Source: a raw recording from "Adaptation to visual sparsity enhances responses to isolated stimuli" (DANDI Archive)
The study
The authors image genetically targeted neurons of the motion-vision pathways in the optic lobe of living, head-fixed Drosophila by two-photon microscopy while the fly views light and dark patterns. They ask how these neurons adapt to stimulus sparsity, that is, whether contrast changes are rare and isolated or dense. The optic lobe is built of repeating columns, neighbouring columns serving neighbouring points of the visual field.

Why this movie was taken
It is one of many recordings across cell types, not chosen for what it shows. Mi1 neurons (ON-pathway medulla cells; listed genotype +;UASGC6f;R19F01) express GCaMP6f, brighter when calcium rises. Female, 2-7 days old; one optical plane. Top: fluorescence. Bottom: difference from each pixel's median in this clip (grey none, white brighter, black dimmer). One minute, starting 10.6 min into a 15 min recording; 195 frames, each averaging 4 raw frames, about 0.31 s apart at the stated 13 frames/s (the file also carries a conflicting rate of 3). Background subtracted and smoothed; bleaching not corrected. Stimuli, their times and the scale are not recorded; orientation may be rotated or mirrored. Speckle is photon noise; paired black and white edges may be tissue motion; faint stripes may be stray stimulus light.

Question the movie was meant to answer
Does calcium in Mi1 neurons change during visual stimulation, and if so when, where and in which direction?

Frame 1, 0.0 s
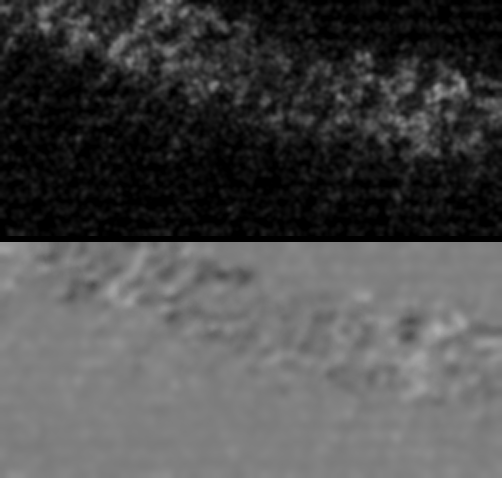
Mi1 neurons repeat once per column across the medulla, so the labelled band here is a row of neighbouring neurites, each serving a neighbouring point in the fly's view. From other work, photoreceptors drive the lamina neuron L1, whose glutamate release onto Mi1 falls when light brightens. Losing the glutamate-gated chloride channel GluClα brain-wide abolishes Mi1's ON response, but losing it in Mi1 alone does not, and GABA receptors contribute too (PMC6845231). Brightening therefore probably frees Mi1 from several inhibitory inputs; below, L1 inhibition stands for that set. Mi1 then depolarises, calcium enters and its cholinergic terminals excite T4 (PMC8891015), the ON motion detector. GCaMP6f reports that calcium with a lag of tenths of a second, so brief events will be blurred at this sampling. The experiment asks how this ON signal depends on whether contrast changes are rare or dense.

At this moment the Mi1 population shows no common rise or fall. GCaMP6f fluorescence is dim and patchy along the band, probably resting calcium in clustered arbors, though which medulla layer this is cannot be told. Against the clip median, a slanting strip of neurites and several patches at the opposite end of the band sit higher, while close neighbours sit lower. The row also sits slightly off its usual position, so displacement probably makes most of these adjacent bright and dark edges, and photon noise is high. One frame cannot establish a response.

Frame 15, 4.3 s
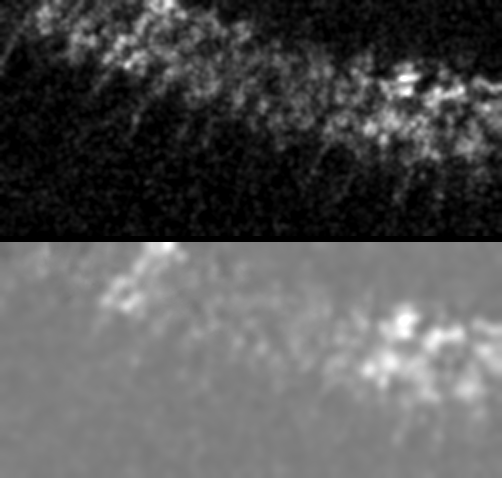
Mi1 neurons now show two calcium transients that are shared along the row at first and strongest in particular groups of columns. Fluorescence dips by 20-40% along most of the band at 1.5-1.8 s. It then rises by 2.5-3.1 s, mainly in two separated groups, falls below the median by 3.4-3.7 s and rises again at 4.0 s. This second rise begins along the whole row, middle columns included. By 4.3 s it has narrowed to the cluster at one end and a slanting strip of neurites in the other group. One patch in the end cluster swings from about 45% below its median to 65% above, then from 28% below to 107% above. The bright clusters lack matching dark edges, so tissue displacement alone explains this poorly.

Probably the columns see repeated brightening, the second time first broad and then local: L1 inhibition lifts, Mi1 depolarises and calcium enters, then is cleared when the light dims. Without stimulus times, spontaneous or state-driven activity remains possible. Dips are smaller than rises, consistent with low resting calcium and GCaMP6f's weak sensitivity there. Thin processes leaving the band, probably Mi1 axons along the columns, brighten with the arbors at 4.0-4.3 s.

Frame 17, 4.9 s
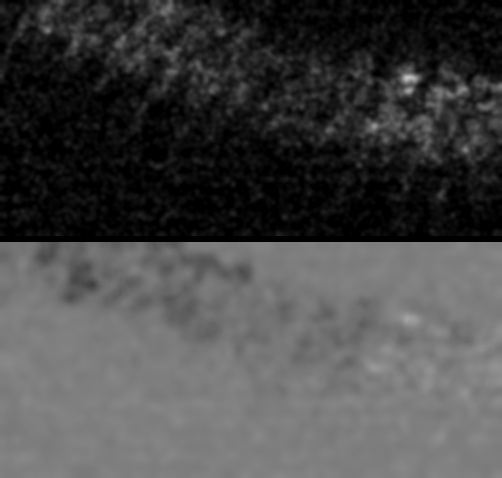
Mi1 calcium is now falling across the whole row of columns, and the transient is over within about 0.6 s. The end cluster loses roughly half of its excess by 4.6 s and is near its median by 4.9 s, with only a few small patches still elevated. The slanting strip fades too, while the neurites flanking it are already below the median at 4.6 s and most of that end is below it by 4.9 s. The end cluster probably finishes later because it started higher, so this need not mean that light swept across the columns.

Pumps and buffers are probably clearing calcium once its entry through voltage-gated channels drops, and GCaMP6f unbinding slows the apparent decay. Dimming would do this by reactivating L1, whose glutamate hyperpolarises Mi1, but a transient response fading under steady light would look similar. The dip need not mean inhibition below rest, since frequent activity would lift the median above resting calcium.

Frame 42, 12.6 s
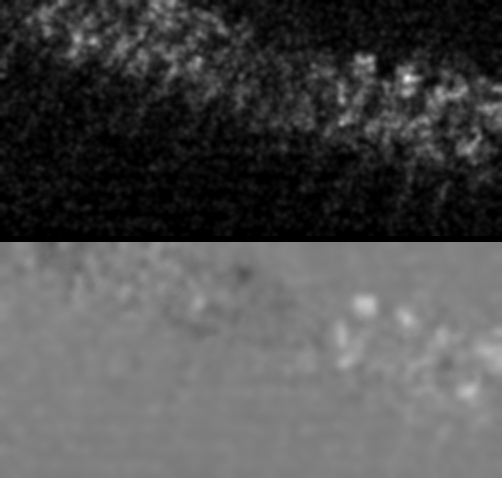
Mi1 neurons fall to a shared low, rise together, fall again and only then become active in selected columns. By 6.2-6.8 s nearly the whole row lies about 40-65% below its median, including the patch that was brightest at 4.9 s. A few arbors at the end cluster lift first, at 7.1 s; the whole row then gains calcium at 7.7-8.0 s and is about 60% below its median again by 9.2 s. From 9.8 s recovery is uneven: calcium at the end cluster is broadly raised at 10.2 s, low at 11.4 s and raised from 12.0 to 12.6 s.

Several of the same small arbors stand out in both later rises, while the middle columns, near their median at 10.2 s, are slightly below it at 12.6 s. At 11.4 s a patch at the opposite end brightens as the end cluster dips, and that end peaks at 11.7 s, before the end cluster. The shared rise and lows probably follow broad brightening and dimming, though a focus shift could deepen the lows. After about 10 s each column more probably follows light at its own point in the visual field, as L1 inhibition lifts and returns locally; a single arousal signal or uniform flash fits that poorly. Processes leaving the band brighten with the row at 7.7-8.0 and 9.8 s, perhaps because calcium also rises in Mi1 axons.

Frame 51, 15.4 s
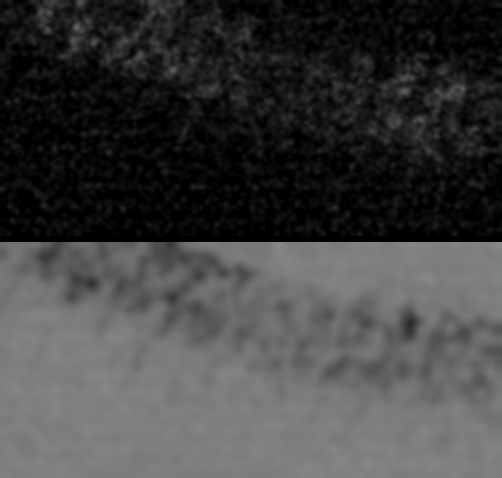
Mi1 neurons lose calcium along the whole row and end at a deeper shared low. The end-cluster transient first broadens: by 12.9 s its hottest arbors have weakened while their neighbours have risen, and the opposite end is slightly raised, so neighbouring columns peak at different moments. By 13.5 s most of the row is just below its median. Recovery around 14.5-14.8 s is weak and patchy, and the slanting paired edges at 14.8 s suggest that tissue displacement contributes.

At 15.4 s both ends and the middle are low together, and one arbor that was bright at 12.6 s is now the darkest. Probably common dimming has reactivated L1, whose glutamate holds Mi1 hyperpolarised while pumps clear calcium. A focus shift would also darken the brightest arbors most, so this low cannot be assigned to inhibition alone. It also weakens my earlier remark that dips are smaller than rises: this one is comparable to many rises, so the median probably includes appreciable ongoing activity.

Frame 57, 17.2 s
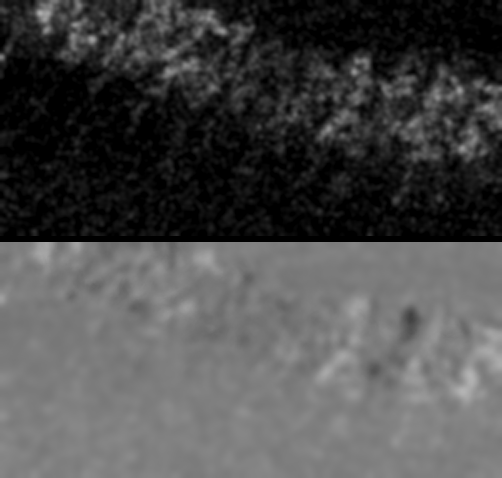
Mi1 neurons leave the shared low at two different times. The row stays low through 16.0 s; then, by 16.3 s, arbors at the end holding the darkest arbor gain calcium, and a few exceed the median. Activity there spreads patchily toward the middle at 16.6 s and eases at 16.9 s, while the opposite end is still well below its median. That opposite end then climbs to or above its median within one 0.3 s sample, as the first end rises again and faint processes below the band brighten.

Probably local brightening first lifted L1 inhibition from one set of columns, and a broader brightening then released both ends, letting Mi1 depolarise and calcium enter. The staggered recovery argues against a uniform focus shift for the first rise, but the near-synchronous last step could include one. The darkest arbor partly recovers at 16.0 s, then stays low while its neighbours rise: its column may still be inhibited, or the neurite may have moved out of the plane.

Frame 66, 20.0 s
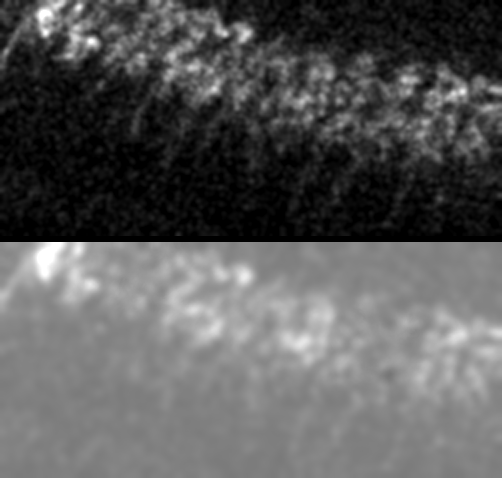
Mi1 neurons fall back to a shared low, recover slowly, then gain calcium together along most of the row. By 17.8 s both ends are below the median, and they remain so at 18.2 s. The middle regains its median by 18.5 s and the ends follow unevenly. Between 19.7 and 20.0 s calcium rises within one sample, strongly even in the middle columns, which roughly double over their median and which several earlier events brightened only weakly. Probably dimming restored L1's inhibition, and a broad brightening then lifted it, letting Mi1 depolarise.

The arbor at the tip opposite the usual end cluster behaves differently: with its thin attached process, probably an axon, it doubles between 18.2 and 19.4 s while most of the row stays near its median, then rises further with the rest at 20.0 s. That could be local ON activity, but arbor and process change together and apart from their neighbours, so some tissue may have shifted into the plane. The darkest arbor rises with its neighbours to about 30% above its median at 20.0 s, so its low was reversible, whether from inhibition or displacement.

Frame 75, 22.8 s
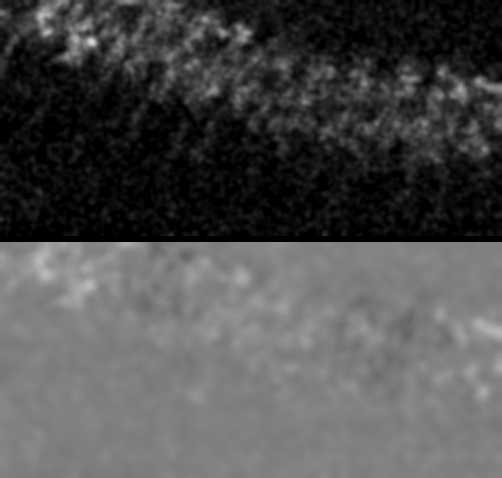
Mi1 neurons pass through a run of closely spaced calcium rises before the row falls back. The row eases by 20.3 s, rises again at 20.9 s, sags at 21.5-21.8 s, then rises broadly at 22.2 s. Until then most columns stay near or above their median, so calcium probably does not clear fully between events. A patch between the middle columns and the usual end cluster remains at or below its median from 20.9 to 21.8 s and joins only at 22.2 s. Probably its L1 input lifted later, as expected if light differs between points in view.

By 22.8 s calcium is near the median, with both ends patchily above it and some neurites below. Dimming or a fading ON response could explain this. The opposite tip arbor and its process stay bright through the 21.5-21.8 s sag, then dim sharply, and the axon-like processes below the band nearly vanish, so a plane shift may contribute.

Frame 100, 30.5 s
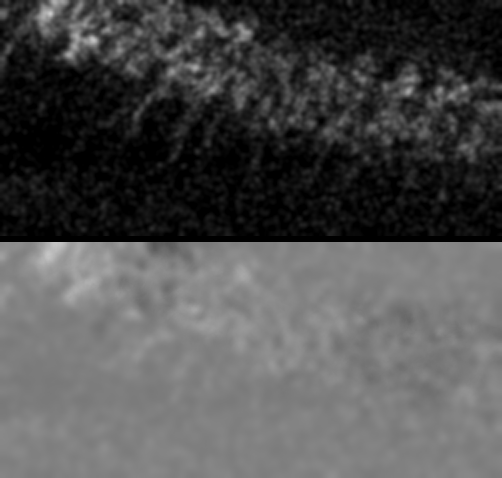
Mi1 calcium keeps cycling, in short row-wide rises that favour the tip end, the end opposite the end cluster. At 23.7 s the whole row is raised by about half over its median; within one sample most of that is lost, leaving small arbors at the tip end, with patches toward the middle, at 24.0 s. By 25.2-25.5 s most of the row is well below its median. At 26.5 s the tip end rises almost alone, but by 27.4-27.7 s nearly the whole row has joined. The row falls at 28.0 s, rises again at 28.6 s, dips at 29.2 s and is raised at the tip end and middle by 30.5 s. Probably broad brightenings lift L1 inhibition repeatedly, with weaker or fewer brightenings over the far half, which holds the end cluster.

In that far half, one arbor stays below its median for most of 24.0-29.2 s even while neighbours are raised, reaching it only at 27.4-27.7 s, and largely recovers by 30.5 s. Weak local input would do this, but so would a neurite leaving the plane. The best-seen process is dim at 24.0 s yet raised during the 25.2 s low and again at 30.5 s. Its visibility therefore probably depends partly on plane shifts, weakening my earlier reading of axonal calcium.

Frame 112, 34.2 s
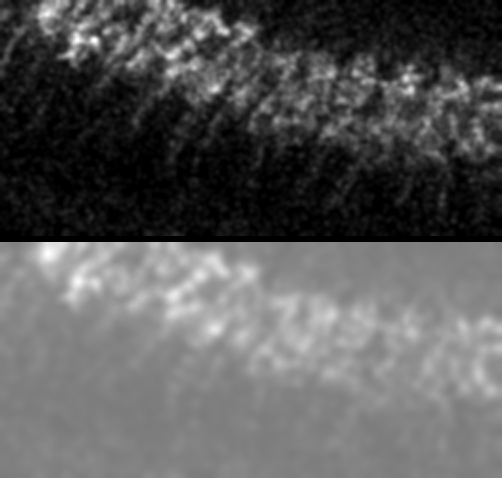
Mi1 neurons go through several partial rises and falls, then gain calcium along the whole row, about as strongly as at 20.0 and 22.2 s. The row rises at 30.8 and 31.4 s; at 31.1 s, between them, the tip-end cluster and middle columns stay raised while much of the far half, with the old end cluster, is back at its median. Nearly everything is at or below its median by 32.9 s. The tip-end cluster and middle rise again at 33.5 s, and by 34.2 s every part of the row is elevated, least in the far half nearest the middle. Probably a broad brightening silenced L1 over most columns, so Mi1 depolarised together; a row-wide arousal effect remains possible.

The far half clearly can respond, so its weaker earlier rises probably reflected its input. The arbor there that stayed dark before sinks again at 32.3-32.9 s, then exceeds its median by about 40% at 34.2 s, showing that its low is reversible. Axon-like processes appear below much of the row at the peak, consistent with calcium reaching axons, though the sharper neurites suggest that focus contributes. Stray light that is uniform over the field has already been subtracted, so it cannot account for this rise.

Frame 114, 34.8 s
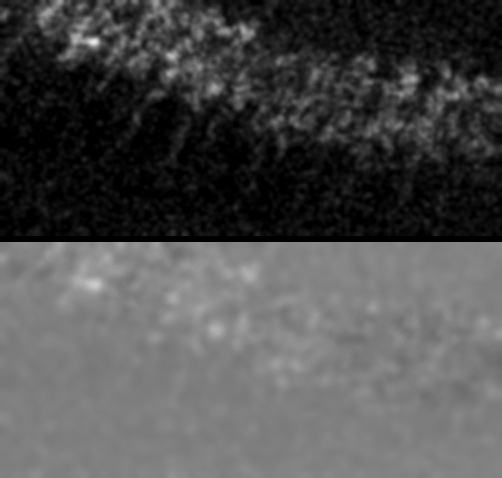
Mi1 neurons lose most of their row-wide calcium signal within one 0.3 s sample, then drift more slowly back to about their median. By 34.5 s about 70% of the excess is gone, in both halves of the row. By 34.8 s the far half is at or slightly below its median, while the tip-end cluster and middle keep only scattered raised arbors. So fast a fall is near the limit set by the sensor, since GCaMP6 signals decay at 1-5 per second at room temperature in other work (PMC5138832). Calcium entry therefore probably stopped abruptly, as when dimming restores L1's glutamatergic inhibition or a brief ON response ends. A slowly waning arousal state fits less well, though a focus shift could exaggerate the drop.

One small tip-end arbor re-brightens at 34.8 s as its neighbours fade, perhaps through local input or displacement. Most far-half axon-like processes fade with the arbors, consistent with axonal calcium falling, but a couple near the tip-end cluster remain visible, so focus still matters.

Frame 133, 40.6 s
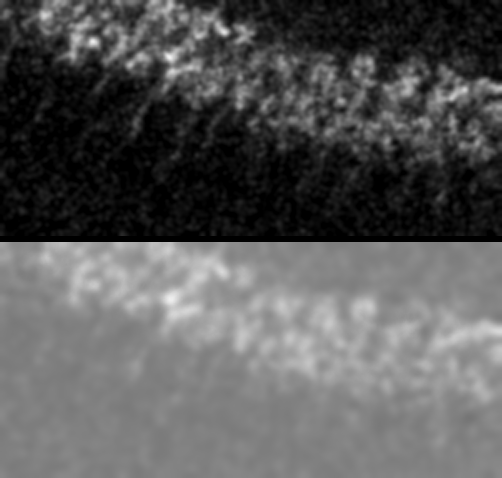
Mi1 neurons gain calcium along the whole row, lose it, then rise again and are still elevated at 40.6 s. The row brightens at 35.1 and 35.7 s, with a dip between; by 36.6 s most of it is back near its median with the far end below it. The low then spreads: by 37.8 s the whole row is about a third below its median, deepest in the far half, after a brief recovery at 37.5 s. Calcium rises within one sample at 38.8 s and stays raised until 40.6 s, with peaks at 39.4, 40.0 and 40.6 s, the last the strongest. Probably broad brightening repeatedly lifted L1 inhibition, faster than calcium could clear between events.

The strongest arbors change within it. A slanting strip on the inner side of the tip-end cluster, a neighbour of the strip active at 4.3 s rather than the same one, leads at 38.8 s. The outer cluster and far end stand out at 39.7 s, and the inner strip is strong again at 40.6 s. This local reshuffling suggests column-specific input over a common drive. An axon-like process joined to the inner strip brightens with it at 35.7 and 38.8 s, supporting calcium entry into axons, though it also brightens at 37.5 s while the strip is near its median, and focus may contribute.

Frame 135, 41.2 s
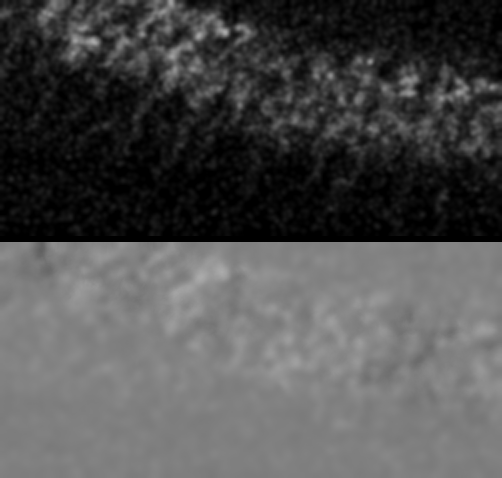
Mi1 neurons lose the row-wide calcium rise within about 0.6 s, but not all columns fall together. By 40.9 s the outer tip-end cluster has lost essentially all its excess, while the inner slanting strip, parts of the middle columns and the far end stay clearly raised. By 41.2 s nearly every arbor is close to its median; the inner strip and some middle columns remain above it, and a far-half patch and the outermost edge dip below.

Dimming has probably restored L1's glutamatergic inhibition, so calcium entry stops and pumps clear the rest; a fading ON response would look similar. The outer cluster and the inner part of the far half started at similar levels, 50-60% above their medians, yet only the cluster emptied in one sample, so starting level alone does not set when a column finishes, as I suggested at 4.9 s. Staggered input is likelier, though displacement could contribute.

The axon-like process joined to the inner strip dims as the strip fades, consistent with falling axonal calcium, but thin processes under the far half still show as their arbors dim, so focus still matters.

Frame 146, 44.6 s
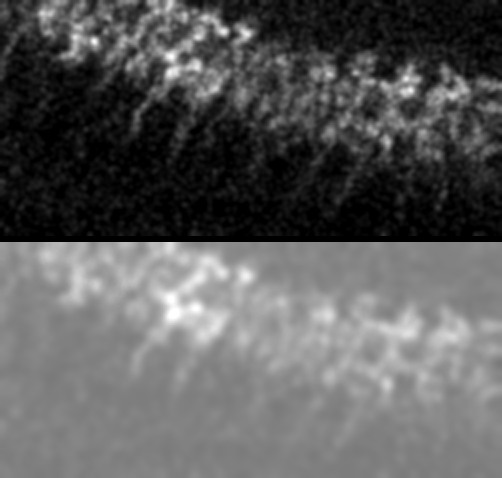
Mi1 neurons gain calcium along the row twice, and between the two rises the two halves behave differently. At 41.8 s the far half is below its median while the tip-end cluster is only patchily raised; by 42.5 s every part of the row is up. The far half then falls back to about its median by 43.4 s, with some arbors below, whereas the tip-end cluster and inner slanting strip weaken but stay elevated. All columns rise again by 44.0 s, and at 44.6 s the inner strip, middle and far half are higher still, giving one of the strongest row-wide rises so far.

Probably two broad brightenings lifted L1 inhibition everywhere, while dimming between them restored it mainly over the far half. Calcium left in the strip could have added to the second rise. A lasting focus shift toward the tip-end cluster is an alternative, and the bright line beside darker arbors at 43.4 s suggests some displacement.

The process joined to the inner strip stays raised with it from 42.5 s, and far-half processes are clearer at 42.5 and 44.6 s, supporting axonal calcium entry. It is already visible at 41.8 s, however, when the strip is only slightly raised, so focus still contributes.

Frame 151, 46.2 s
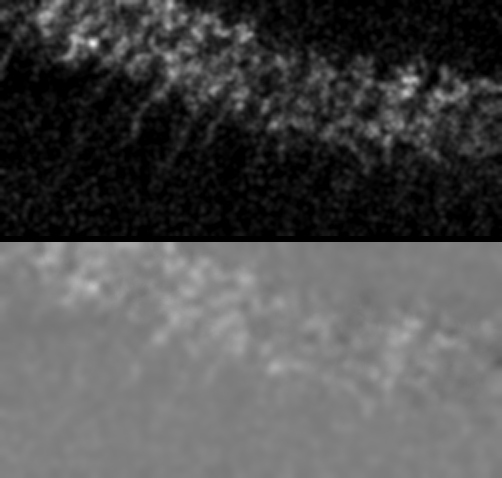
Mi1 neurons lose the row-wide calcium rise over about 1.5 s, but a further rise interrupts the fall. Calcium has partly dropped along the row by 44.9 s, then climbs again at 45.2 s in the inner slanting strip, middle columns and far half, with the inner arbors of the strip strongest. The outer tip-end cluster barely joins and recovers only modestly at 45.8 s, when the row as a whole lifts slightly once more. By 46.2 s most columns are near or slightly above their median.

Probably a brief second brightening lifted L1 inhibition from most columns but less from the outer tip-end cluster, before dimming or a fading ON response let pumps clear the calcium. Such closely spaced inputs would prolong the elevation compared with the abrupt fall at 34.5 s.

The process joined to the strip fades at 45.2 s just as the strip peaks, which weakens my earlier link between its brightness and axonal calcium; displacement probably contributes.

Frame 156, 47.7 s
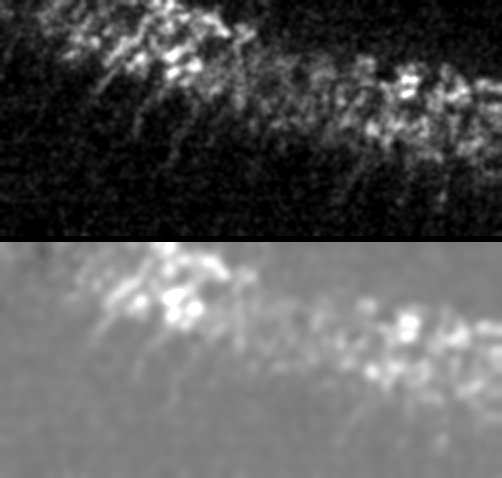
Mi1 neurons go through a small rise and fall, then gain calcium abruptly in two separated groups of columns while the outermost columns lose it. A rise at 46.5 s, strongest at the tip end, inner columns and middle, fades at 46.8 s, and by 47.1 s the far half is below its median while the tip-end cluster stays raised. The row partly recovers at 47.4 s. Within one further sample, the inner part of the tip-end cluster, with both of its slanting strips, and many far-half arbors rise steeply to roughly double their medians. The middle columns brighten less, and the outer tip-end cluster falls from about 40% above its median to near it, its outermost arbor going below.

Probably brightening lifted L1 inhibition at two places in view, letting those Mi1 cells depolarise, while light dimmed over the outermost columns. A uniform flash or arousal signal fits opposite changes poorly.

A process joined to the outer of the two strips, the one active at 4.3 s, brightens with the rise, consistent with axonal calcium. The sharper neurites suggest some displacement too, and other processes stayed visible through the 47.1 s low.

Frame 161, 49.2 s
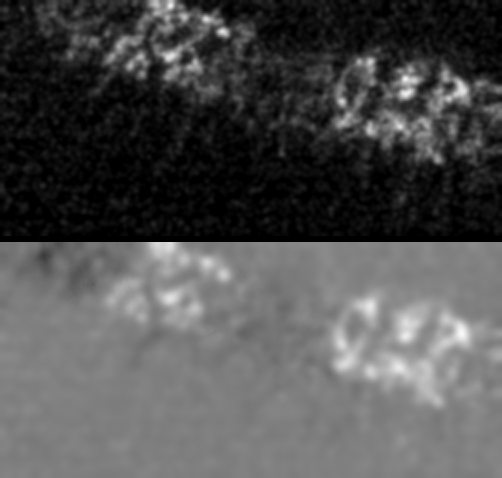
Mi1 neurons reach the strongest calcium rise yet and split sharply into active and quiet columns. At 48.0 s the inner tip-end group and the far half peak at about 2.5 times or more their medians; the row as a whole is more than double its median, well above any earlier rise. The middle columns join more weakly and fall back to about their median by 48.6 s, while the outer tip-end cluster goes below its median by 48.3-48.6 s and stays there.

Probably strong local brightening lifts L1 inhibition over two sets of columns, while darker areas between and beside them hold the others down. The two groups then decay differently. The inner tip-end group loses over half its excess by 48.6 s, whereas the far half needs about 1.2 s to lose that share, against 0.3 s at 34.5 s. In the far half calcium entry therefore probably wanes as the ON response adapts rather than stopping abruptly. A ring of neurites there, probably outlining one column, stays raised beside quiet neighbours.

The same arbors fade in place, so plane shift explains little here. The process joined to the outer strip peaks and fades with it, consistent with axonal calcium.

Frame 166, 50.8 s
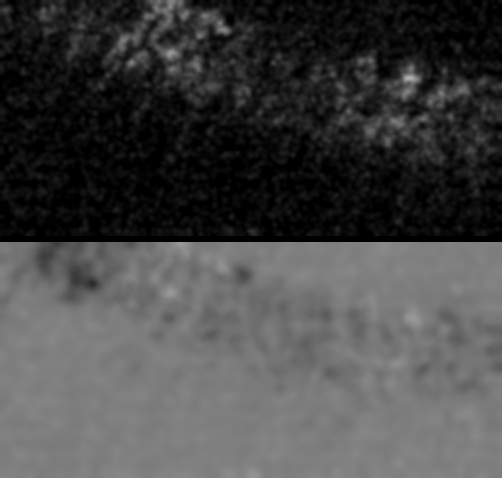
Mi1 neurons in the two active groups now separate in time: the far half keeps losing calcium while the inner tip-end group gains it again. Between 49.2 and 49.8 s the far-half ring and its neighbours lose most of their excess, reaching or slipping below their median by 50.5 s. Meanwhile the outer slanting strip and its neighbours climb to a second peak at 49.8-50.2 s, then fall to about 15-30% below their median by 50.8 s. The outer tip-end cluster stays about 40-60% below its median throughout.

Probably dimming restored L1's glutamatergic inhibition over the far half, while a new brightening briefly lifted it from the inner tip-end group. A single flash or arousal signal explains these opposite changes poorly. The renewed rise suggests that changing local light, not only the adaptation I proposed at 49.2 s, shaped the decay.

The process joined to the outer strip stands out at 49.8-50.2 s and fades with it, consistent with calcium entering an axon, though some displacement could help reveal it.

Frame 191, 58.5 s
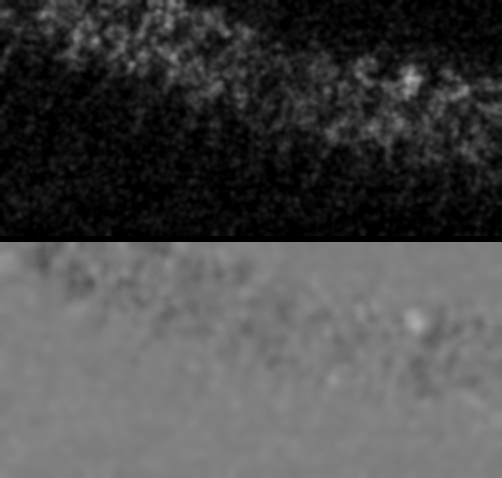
Mi1 neurons in the same two groups of columns gain calcium again, strongly at 51.4-52.0 s and more weakly afterwards, while the columns between them stay quiet. At 52.0 s calcium is raised in the outer slanting strip with its neighbours, and most in the far-half ring, where one arbor is more than double its median. By 52.6-53.2 s the tip-end group is below its median and the far half near it. The strip and a few far-half arbors are modestly raised again at 53.8-54.5 s and, after a dip at 54.8 s, from 55.4 to 56.9 s. By 57.2 s only some far-half arbors are up, and at 58.5 s most of the row is 10-25% below its median.

This recurrence in fixed places probably reflects a patterned stimulus repeatedly lifting L1 inhibition there. The smaller later rises could be adaptation or weaker input.

The outer tip-end cluster stays about half below its median until 58.2 s, apart from a brief partial recovery at 52.3 s, and recovers partly at 58.5 s. The middle columns follow a similar course from 52.6 s. These lows are reversible and fit sustained inhibition under dim light. One far-half arbor never falls below its median, perhaps from residual calcium, though a dark edge beside it at 58.5 s suggests some displacement. The strip's process is clear at 51.4-52.0 s, consistent with axonal calcium.

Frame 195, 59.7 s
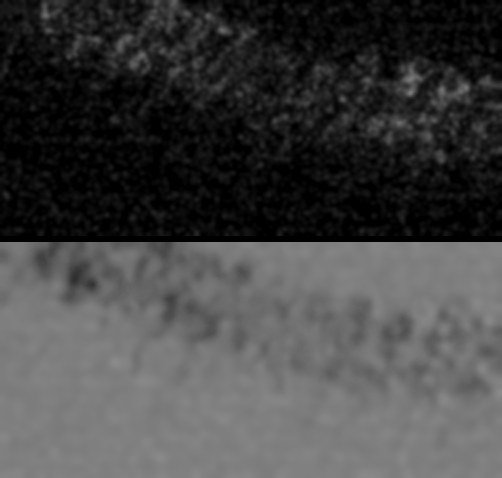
Mi1 neurons gain calcium in one last transient, then lose it along the whole row and end at a shared low. By 58.8 s calcium has risen in the inner tip-end group, across the far half and in the middle columns, which climb from over 50% below their median at 58.2 s to about 20% above it. The outermost tip-end columns recover only partly and stay below theirs. By 59.1 s the far half has lost its excess and the outer cluster is well below its median, yet a few inner-cluster arbors remain raised. Most of the row is below its median at 59.4 s and lower still at 59.7 s, deepest in the outer tip-end cluster and the slanting strips.

Probably a broad brightening briefly lifted L1 inhibition from most columns, including those quiet since 48.6 s, and broad dimming then restored it. The staggered loss favours changing input, although a focus shift could deepen the final low.

The far-half arbor whose calcium I said might persist now falls below its median too, so that elevation was temporary. The outer strip's process also drops below its median, consistent with low axonal calcium or displacement.

